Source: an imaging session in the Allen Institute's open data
# When the eye moves, an old picture becomes new: layer 2/3 of mouse primary visual cortex

A mouse is paid in water for noticing when a flashing picture is replaced by another. Its visual cortex seems well suited to the job, because neurons answer a new picture more strongly than a repeated one. Yet in the patch of cortex recorded here, the mouse could produce about as large a response with no change on the screen. It only had to move its eye. After a small sideways jump of gaze, the same picture drove the population about twice as hard as usual, largely through cells that normally ignored it. A difference of a few degrees in where the eye rested also rearranged the active cells, far more than half an hour of elapsed time did.

To these neurons, then, "the same image" seems to mean the same image in the same place on the retina. The mouse itself rarely reported its eye movements as changes, though it made them mostly when it was reporting little else.

## The circuit and the experiment

Pyramidal cells in layer 2/3 of primary visual cortex (V1) each analyse a small part of the visual field. They receive input from layer 4, from the thalamus and from one another, are held in check by local inhibitory cells, and send their output to higher visual areas. Here 463 excitatory cells, 175 micrometres below the surface, were imaged 31 times a second in a 138-day-old male mouse. They carried the slow calcium indicator GCaMP6s, which brightens when a cell fires.

The head-fixed mouse stood on a running disc. For an hour, one of eight natural photographs appeared for 250 ms every 750 ms, and a lick within 750 ms of a change of photograph earned water. A few flashes were omitted. Grey screen preceded and followed the task, and a film ended the session. The mouse had been trained on other photographs and had seen this set in three earlier sessions.

It spent the first five minutes of the task sitting still and licking impulsively. It then ran for 83% of the remaining 55 minutes, on which most of the numbers below rest. It was a slow and intermittent worker, catching 87 of 256 changes and licking at 4 of 35 sham changes. In those 55 minutes it made 342 horizontal saccades, or rapid eye jumps, typically of about 7 degrees. Eye angles are estimated from the size of the eye on video and are approximate.

A "response" below is the fluorescence that a flash adds to a cell, after removing the glow of the surrounding tissue. "Events" are the distinct calcium transients, which probably reflect bursts of spikes and miss weaker firing. Measurements come from this one mouse, and other work is named where it is used.

## A few cells carry each picture

The population was very quiet. The median cell produced 0.4 events a minute, and ten cells supplied half of the summed event activity. A quarter of the cells, 118, responded clearly and consistently to a favourite photograph, with 10 to 20 cells for each of the eight. Their second-best photograph drove them only a fifth as well. These are the "selective cells" in what follows.

Sparse as it was, this activity was unambiguous. With the eye at rest, the population's response to a single flash identified the photograph 97% of the time on held-out trials, where chance is 12.5%. Such a code is usually attributed to local inhibition and the firing threshold, which let only a cell's best-matched inputs produce spikes.

## A saccade makes a repeated picture count as new

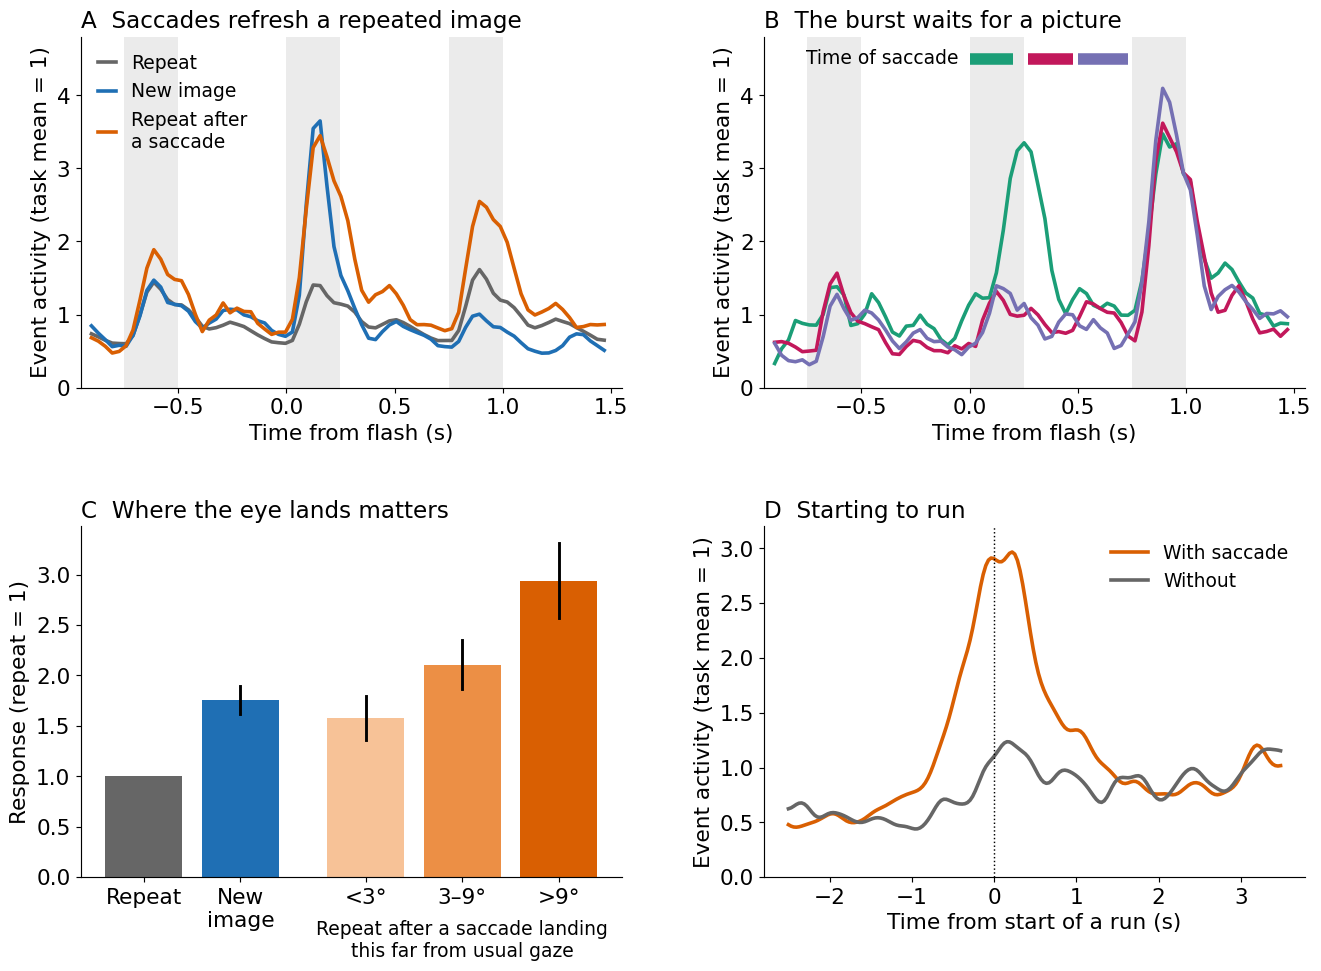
A new photograph evoked 1.7 times the population response of a repeat (95% interval 1.6 to 1.9). A repeat that followed a saccade in the preceding grey gap evoked 2.2 times the response (2.0 to 2.4; 154 flashes). On average, 3 cells produced an event on an ordinary repeat, 7 or 8 on a new photograph and 10 after a saccade. Panel A shows the time course of events, with flashes shaded. These counts and panels A and B leave out two exceptional flashes after saccades, on which the whole field lit up.

Saccades away from the usual resting position gave a factor of 2.6, and saccades back towards it gave 1.7. Where the eye landed mattered more than how far it jumped. The factor rose from 1.6 for landings within 3 degrees of the usual position to 2.9 beyond 9 degrees (panel C).

The timing shows that the burst was mainly visual (panel B). When the eye jumped while a picture was on the screen, the cells fired at once. When it jumped during the grey gap, they did little until the next picture arrived, up to half a second later. Saccades on the prolonged grey screen added some activity, about 0.8 of an ordinary flash response, but saccades during the film added about 2.

Saccades tended to come as the mouse set off running, when its pupil was also widening, so arousal is the obvious rival. It explains only part of the effect. In 90 running starts with a saccade, event activity rose to 2.2 times the task average. In 59 starts without one it reached 1.1 times the average (panel D); the mouse ran faster in those, though its pupil widened less. The contrast was smaller in total fluorescence, at 2.2 against 1.5. Saccades made when the mouse was already running, mostly returns, gave a factor of only 1.4. Allowing for speed, acceleration, pupil size, licking and brain movement still left a saccade adding 0.9 of a normal response (0.7 to 1.1), the same as a new photograph added. Much of what looks like a response to starting a run was therefore tied to the eye.

The likely mechanism is that adaptation belongs to particular inputs. Repetition weakens the pathways that a picture uses, and shifting the picture across the retina brings rested ones into play. In keeping with this, the boost faded when the eye held its new position, from 2.6 on the first flash to 1.4 and 1.6 on the next two (21 cases). V1 is also known to receive a non-visual, direction-specific saccade signal from the pulvinar nucleus of the thalamus (Miura and Scanziani, Nature, 2022). That input could account for the smaller response on the grey screen, and may contribute to the rest.

## The displaced picture recruits different cells

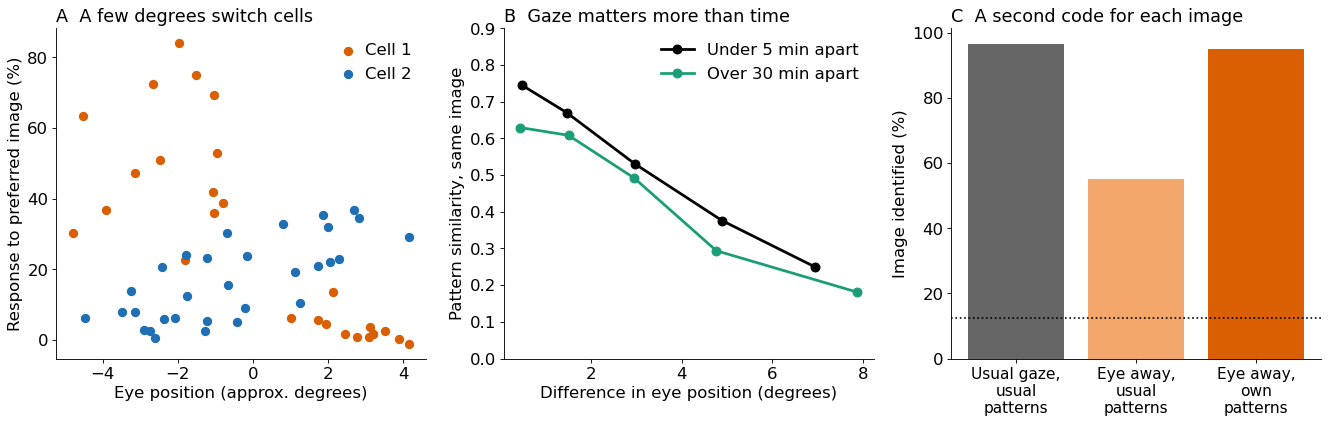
A general rise in excitability should amplify the cells that already prefer the picture. That did not happen. After saccades that left the eye more than 6 degrees from its usual position, the picture's own selective cells gave 0.8 of their normal response. The rest of the population gave four to five times its normal, small response. A real change of photograph raised the two groups' fluorescence about equally, by factors of 1.6 and 1.8, although its extra events also came mainly from the rest.

The recruited activity was orderly (panel C). On 98 flashes seen with the eye far to one side, typically by 11 degrees, the usual population patterns identified the photograph only 55% of the time, compared with 97% at normal gaze. Patterns taken from other such sideways glances identified it 95% of the time. Each photograph thus had a second, reproducible representation that only partly overlapped the first.

This is expected of cells whose receptive fields are fixed on the retina, since moving the eye places different edges and textures inside each field. It also suggests a guess about why outward saccades were the more potent. The cells had seen each photograph hundreds of times from the usual angle and rarely from the other, so the rare view may escape a slower, longer-lasting form of habituation. But nine in ten outward saccades went the same way, so their direction, or simply more contrast in the views on that side, could also be responsible.

## Small shifts of gaze outweigh the passage of time

The eye's resting position was reset by saccades and crept slowly between them, staying mostly within 4 degrees of its average. That was enough to switch cells on and off. Panel A of the figure above shows two clear examples, with a dot for each run of repeats. One cell brightens by about 50% per flash with the eye on one side and is nearly silent with the eye on the other. A second cell does the reverse.

In 73 of the 118 selective cells, the response differed more than twofold between eye positions about 6 degrees apart. In 41, the dependence on gaze was statistically secure after allowing for time, speed and pupil size. Of these, 25 favoured one direction and 16 the other, which a shared change in arousal would not readily produce. Eye position predicted on average 11% of a selective cell's flash-to-flash variance in held-out trials. Speed and pupil size each predicted about 2%, and movement of the tissue under the microscope predicted none.

The population pattern behaved the same way (panel B). Two showings of a photograph within five minutes, with the eye within a degree of the same place, gave patterns that correlated at 0.75. More than half an hour apart at the same gaze, they still correlated at 0.63. Within five minutes but more than 6 degrees apart, they correlated at only 0.25. One degree of gaze cost about as much similarity as 40 minutes, and gaze mattered for all eight photographs.

Some slow change remained. The whole population's response fell from the first to the last quarter of the running period, by 19% for repeats and 26% for new photographs. The selective cells, however, held their average response within 8% while the mouse ran. About 20 of them strengthened or weakened over the hour, and these trends kept over 90% of their size once gaze, speed and pupil were taken into account. Behavioural state is known to contribute to apparent drift in visual cortex (Sadeh and Clopath, eLife, 2022). Here gaze made the pattern fluctuate from minute to minute but explained little of the slow change, which may be neural or may reflect the tissue gradually shifting under the microscope.

## Early cells signal change, and late cells do not

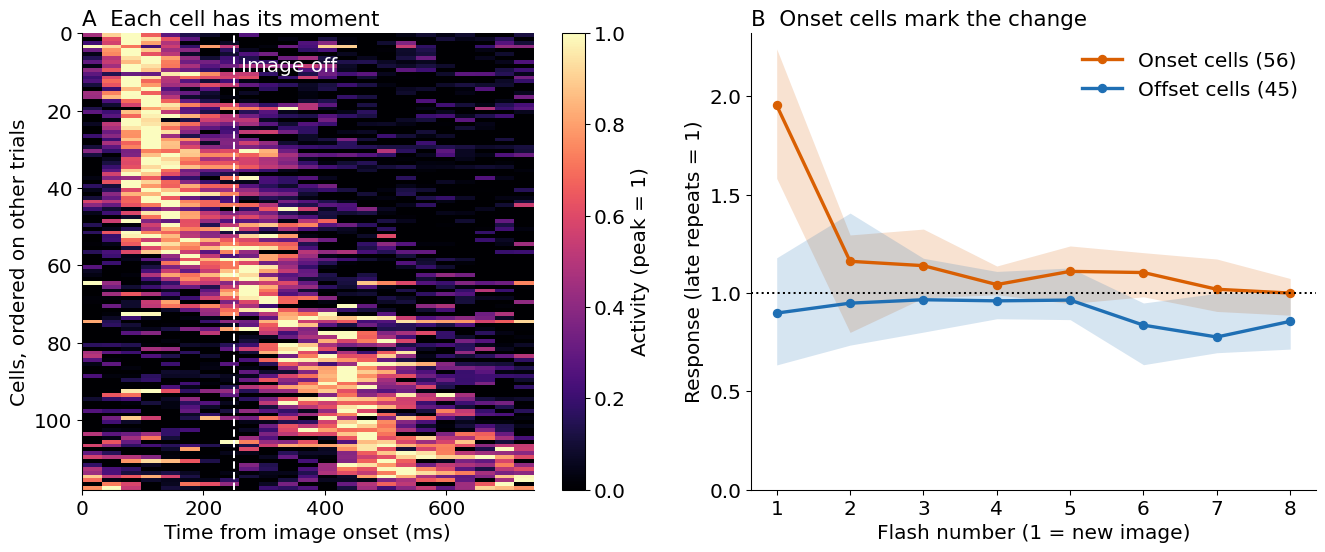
The selective cells fired in a consistent order (panel A). Fifty-six onset cells peaked about 110 ms after the picture appeared. Seventeen peaked around the end of the flash, at about 275 ms. Another 45, or 38% of the group, peaked at about 440 ms, when the screen had been grey for nearly 200 ms. A cell's peak time typically differed by just 32 ms between separate sets of trials. Every photograph had both onset cells and these offset cells.

The offset cells were probably responding to the picture's disappearance, although with only one flash duration a long-delayed response to its arrival would look the same. When a flash was omitted they gave only 8% of their usual response, so they were not simply keeping time or anticipating the next flash. Their activity means that the grey gap contains a picture-specific signal of its own. It could come from inputs that respond when local brightness reverses, or from rebound after inhibition.

The two groups adapted differently (panel B, restricted to flashes during running). The median onset cell answered a new photograph with 1.95 times its response to late repeats. By the second flash this had fallen to 1.16, and there was little further decline. An omission, which lengthened the pause from 0.5 to 1.25 seconds, restored the response to 1.4. Offset cells showed no such preference for a new photograph, responding at 0.9 of their repeat level. The difference between the groups was clear (p < 0.001).

Adaptation in onset cells was therefore almost complete after one flash and partly reversed within a second or so. This fits short-term depression of their input synapses, which has been proposed as the memory that mice use in this task (Hu and colleagues, PLoS Computational Biology, 2021). The offset cells show that the fatigue is not a property of the whole local network.

## Running doubles responses, whatever the speed

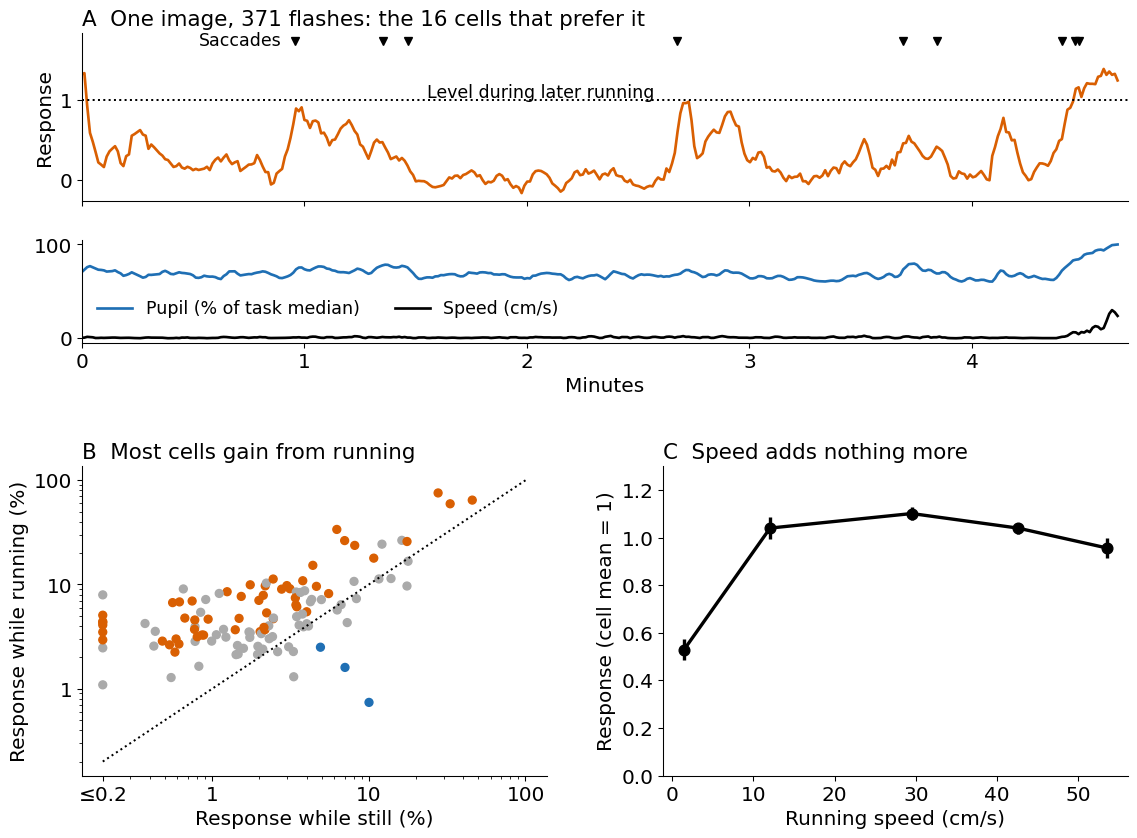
During the mouse's brief stops, the median selective cell gave 43% of its running response, or 59% if only late repeats are compared. Running reliably strengthened 54 of the 118 cells and weakened 3, after allowing for gaze (panel B, orange and blue). The effect resembled a switch. Responses were fully raised at 5 to 20 cm/s and no larger above 50 cm/s (panel C). Single flashes identified the photograph 99% of the time during running and 78% during stops.

Most stops involved licking, so stillness and drinking are hard to separate. However, the 38 still flashes without licking also gave weak responses, even though the pupil was as wide as during running.

The start of the task supplied a natural experiment (panel A). Premature licks postpone the next change, and the mouse licked so persistently that one photograph was shown 371 times over 4.7 minutes. The mouse sat still, with its eye partly closed and its pupil at about two-thirds of its later diameter. The 16 cells that preferred this photograph together gave only about a quarter of their later running response, and the median cell just over a third. Their two largest temporary recoveries each coincided with a saccade, though other saccades did little.

Then the pupil widened, the eye moved and the mouse began to run. Over the last 20 flashes of the same photograph, the cells responded at 117% of their later level. Some 350 repetitions had left no deficit that a change of state and gaze could not remove within seconds. This happened only once, and the contributions of eye, pupil and legs cannot be separated in it.

Running is known to increase visual responses in V1. One proposed route runs through VIP interneurons, which inhibit other inhibitory cells, although those other cells can themselves become more active during running (Pakan and colleagues, eLife, 2016). No interneurons were recorded here.

## The cortex is partly fooled, but the mouse does not lick

If the mouse licked whenever V1 surged, saccades would cause false alarms. A readout trained to recognise changes from these cells, and set to flag 5% of ordinary repeats, flagged 51% of real changes. It also flagged 31% of repeats after a saccade and 23% of repeats after an omission.

The mouse did fall for omissions, licking at 23% of the flashes that followed one, against 6% of ordinary repeats. It licked at only 1 of 93 flashes that followed a saccade, counting those on which it was not already licking, and caught only 1 of 17 real changes that came just after one. But saccades came when it was unlikely to lick at anything. About two-thirds of these flashes fell in lulls, more than ten seconds after the last lick, when the mouse answered only 2% of ordinary repeats and caught only 9% of real changes. A copy of the eye-movement command might tell downstream circuits to discount the surge, but a mouse that is idling or launching into a run offers little evidence for that.

Misses in general were not failures to represent the picture. Within 200 ms, the population identified the new photograph about 97% of the time on both hits and misses. The overall response was nearly the same on hits as on misses (ratio 1.05, interval 0.91 to 1.20). Summed event activity, however, was 1.55 times greater on hits (1.29 to 1.89), so strong bursts may matter to the decision or reflect engagement. Many misses may also have been merely slow, since 51 of the 169 were followed by a lick within about two seconds, most of them just after the deadline.

## What this circuit appears to do

This patch of layer 2/3 reports which features lie on its part of the retina, and its early cells emphasise those that were absent a moment ago. Running sets the strength of that report, and gaze selects the cells that make it. Its change signal is consequently ambiguous, because a new picture, a pause and an eye movement all produce one. Deciding that the world itself has changed may require knowledge of the animal's own movements. That reading rests on correlations in one animal. Shifting the photograph by a few degrees while the eye stays still would test it, and should reproduce most of the burst.

